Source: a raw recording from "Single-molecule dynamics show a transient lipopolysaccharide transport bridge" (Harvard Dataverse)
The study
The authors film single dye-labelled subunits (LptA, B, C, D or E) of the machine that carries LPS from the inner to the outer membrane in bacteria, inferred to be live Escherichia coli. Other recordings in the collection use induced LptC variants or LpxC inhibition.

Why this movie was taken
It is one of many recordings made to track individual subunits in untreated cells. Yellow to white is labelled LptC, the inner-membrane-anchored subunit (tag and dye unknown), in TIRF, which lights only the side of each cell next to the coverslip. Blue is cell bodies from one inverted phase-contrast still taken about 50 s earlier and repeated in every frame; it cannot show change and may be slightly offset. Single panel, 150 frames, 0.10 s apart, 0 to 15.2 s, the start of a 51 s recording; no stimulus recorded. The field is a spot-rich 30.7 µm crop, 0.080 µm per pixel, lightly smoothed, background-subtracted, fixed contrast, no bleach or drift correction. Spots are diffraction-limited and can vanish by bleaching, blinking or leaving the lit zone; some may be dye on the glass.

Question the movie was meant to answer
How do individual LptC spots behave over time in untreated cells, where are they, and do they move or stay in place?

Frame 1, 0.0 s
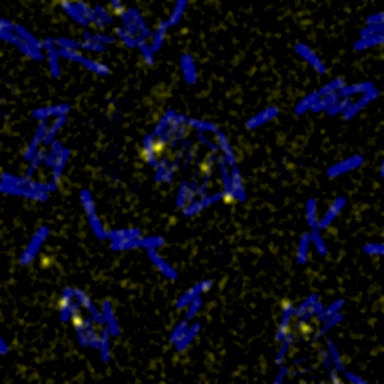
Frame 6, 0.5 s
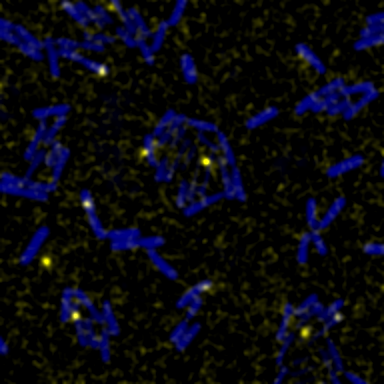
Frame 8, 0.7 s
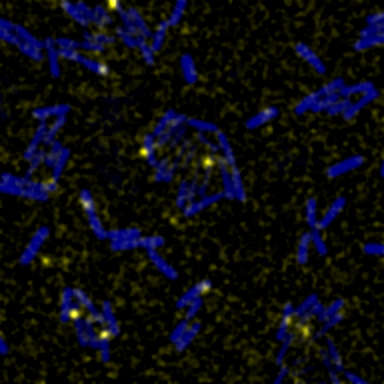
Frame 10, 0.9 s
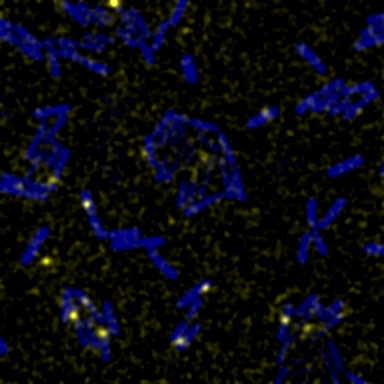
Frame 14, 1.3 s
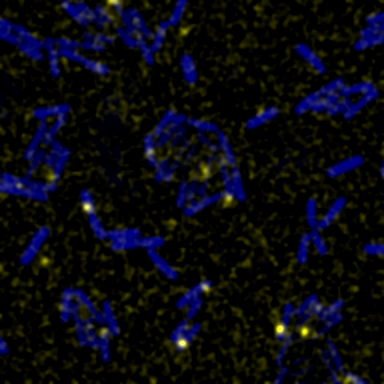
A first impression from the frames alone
Dim emitters away from cells reappear at the same place through the movie, matching the recurrence seen on cells. Frames: the notes do not mention a faint compact patch in empty space at 0.0, 0.7, 0.8, 2.8, 4.3, 5.2, 5.6, 6.4, 8.7, 9.5, 10.4, 13.0, 13.4 and 15.2 s. By eye it stays within about 0.2 to 0.3 µm and is weak or absent in between. A second one, off the top cluster, shows repeatedly from 0.8 to 4.3 s. Established: no inner membrane is visible at either place, so an LPS bridge is not expected to hold LptC there. Inference: dye or labelled debris stuck to glass can go dark and return in place. On-cell reappearance therefore cannot be read as a docking site without this control. If it is fixed, this patch also limits stage drift to a few tenths of a micrometre.

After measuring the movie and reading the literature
Faint off-cell spot stays lit, not reappearing
Two faint spots away from the bacteria are real and stay in place, but one stays lit for the whole clip near the limit of visibility and the other goes out once after 4.5 seconds, so neither shows a molecule going dark for long and coming back.

What could not be tested comes first: the full 51 s raw recording, unlabelled cells and a simultaneous membrane image were unavailable, and blinks of 0.1-0.2 s are below reliable detection here.

The reader asked whether faint spots away from bacteria go dark and return in place, which would weaken any reading of on-cell LptC recurrence as docking. Both named spots are real. The one in the gap lies over 1 µm from any phase outline, stands 54 standard deviations above cell-free positions and is as wide as two other emitters in the field. It drifts with a bright off-cell spot 10 µm away, by about 0.13-0.15 µm over the clip, and the agreement survives removal of the trend. It belongs to the sample, not the camera. The reader's drift limit is right.

The recurrence is not confirmed. In 0 of 150 smoothed frames does the gap spot fall to background, its block means are flat, and its longest weak run, 3 frames, is what shuffling predicts. A simulated constant emitter matches its mean and scatter. Injected blinkers dark for 0.3 s or more every 1-3 s are caught in at least 95% of trials, but rarer or shorter blinks are caught less often, down to 3-18% at 0.1 s. Speaking the other way, 29 frames are weak on their own and there is slight autocorrelation (p=0.02). The named frames sample the brighter moments. Clipping of over half the background pixels makes such a spot slip in and out of view.

The top spot is lit for 4.5 s, with brief dips, at most one near background, then off for the other 10 s. Bleaching or detachment fits, but the cause is inference.

Five of five other movies hold cell-free emitters (33 sites). Thresholding suggests returns at 13, but only 1, borderline, survives comparison with shuffled traces and inspection. At equal thresholds, 11 of 11 on-cell sites chosen for recurrence show dark runs of 0.5 s or more, and the two named spots show none. Moving molecules could explain those, so this does not establish docking.

The caution that bound dye needs a control is sound and already published: immobile substrate-bound dye (PMC3774629), coverslip impurities (PMC6210800) and repeated blinking (PMC7536177). These two spots do not supply evidence for long dark-and-return behaviour. The source paper could not be read. The result is ordinary: real off-cell emitters, with apparent recurrence made largely by noise, display clipping and frame selection.

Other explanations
1. Gap emitter blinks. For: autocorrelation, p=0.02; visible dimming. Against: no dark run at background. Long blinks of 0.3 s or more, about 3%; brief 0.1-0.2 s blinks, about 10%, largely untested.
2. Hot camera pixel. Against: width, and co-drift (detrended r 0.61 and 0.78). Under 2%.
3. LptC on a cell absent from the 50 s old still. Against: over 1 µm from any outline, position follows shared drift. No simultaneous membrane image exists. About 3%.
4. Background noise alone. Excluded, z 54.
5. On-cell recurrence as in-place blinking versus LptC moving in and out. With identical thresholds, 11 of 11 hand-picked on-cell sites have dark runs of at least 0.5 s with later signal; the gap and top spots have 0 of 2. The bright off-cell spot has some by threshold (up to 2.1 s), but after its step its level hovers at threshold and its runs match shuffling (p=0.93-1.0). On-cell sites were chosen for recurrence and hold mobile molecules, so this does not decide the cause.

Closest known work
Nearest: PMC3774629 (opened, passages): non-specifically bound dye gives immobile spots in TIRF single-molecule tracking and skews mobility. Same kind of off-target emitter; differs in mammalian cells, affibody label, no recurrence test. Nothing new is left beyond two instances in this dataset.
PMC6210800 (opened, passages): coverslip impurities imitate target molecules, about 2e7 per cm2 before cleaning; no bacteria.
PMC7536177 (opened, passages): repeated on-off cycles of one fluorophore over seconds can look like clusters; PALM probes.
PMC12684252 (opened, passages): E. coli tracking that drops spots more than 3 pixels outside cells and allows 2-frame gaps for blinking.
PMC3458086 (not opened, listed): substrate artefacts in tracking.

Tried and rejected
Corrected on re-check: an earlier on-cell versus off-cell comparison used unequal thresholds (22 and 13) and was rerun with equal ones. The mixture-model BIC was dropped as evidence after it missed most injected blinkers. The '>5 low frames' injection test was not used, because the resampled on-state already contains the five low frames. A first 500-shuffle test could not reach the 33-site limit, so the strongest sites were rerun with 4000: LptB 130,206 p=0.003 and no-inh 165,260 p=0.007 did not pass. The census used a 0.96 µm margin, omitted the gap, top and bright off-cell spots, and called some sites within a faint phase clump of the main movie free (305,367; 304,344); main-movie census sites were therefore not counted. No formal comparison of dark-gap distributions was attempted.
Processing: smoothing, background subtraction and clipping at zero can turn a steady dim spot into apparent flashes, and probably did; the choice of 48 still frames adds selection. They cannot create a spot that drifts with another emitter. The 15 s excerpt could hide later returns of either spot, including a return of the top spot after 15.2 s.

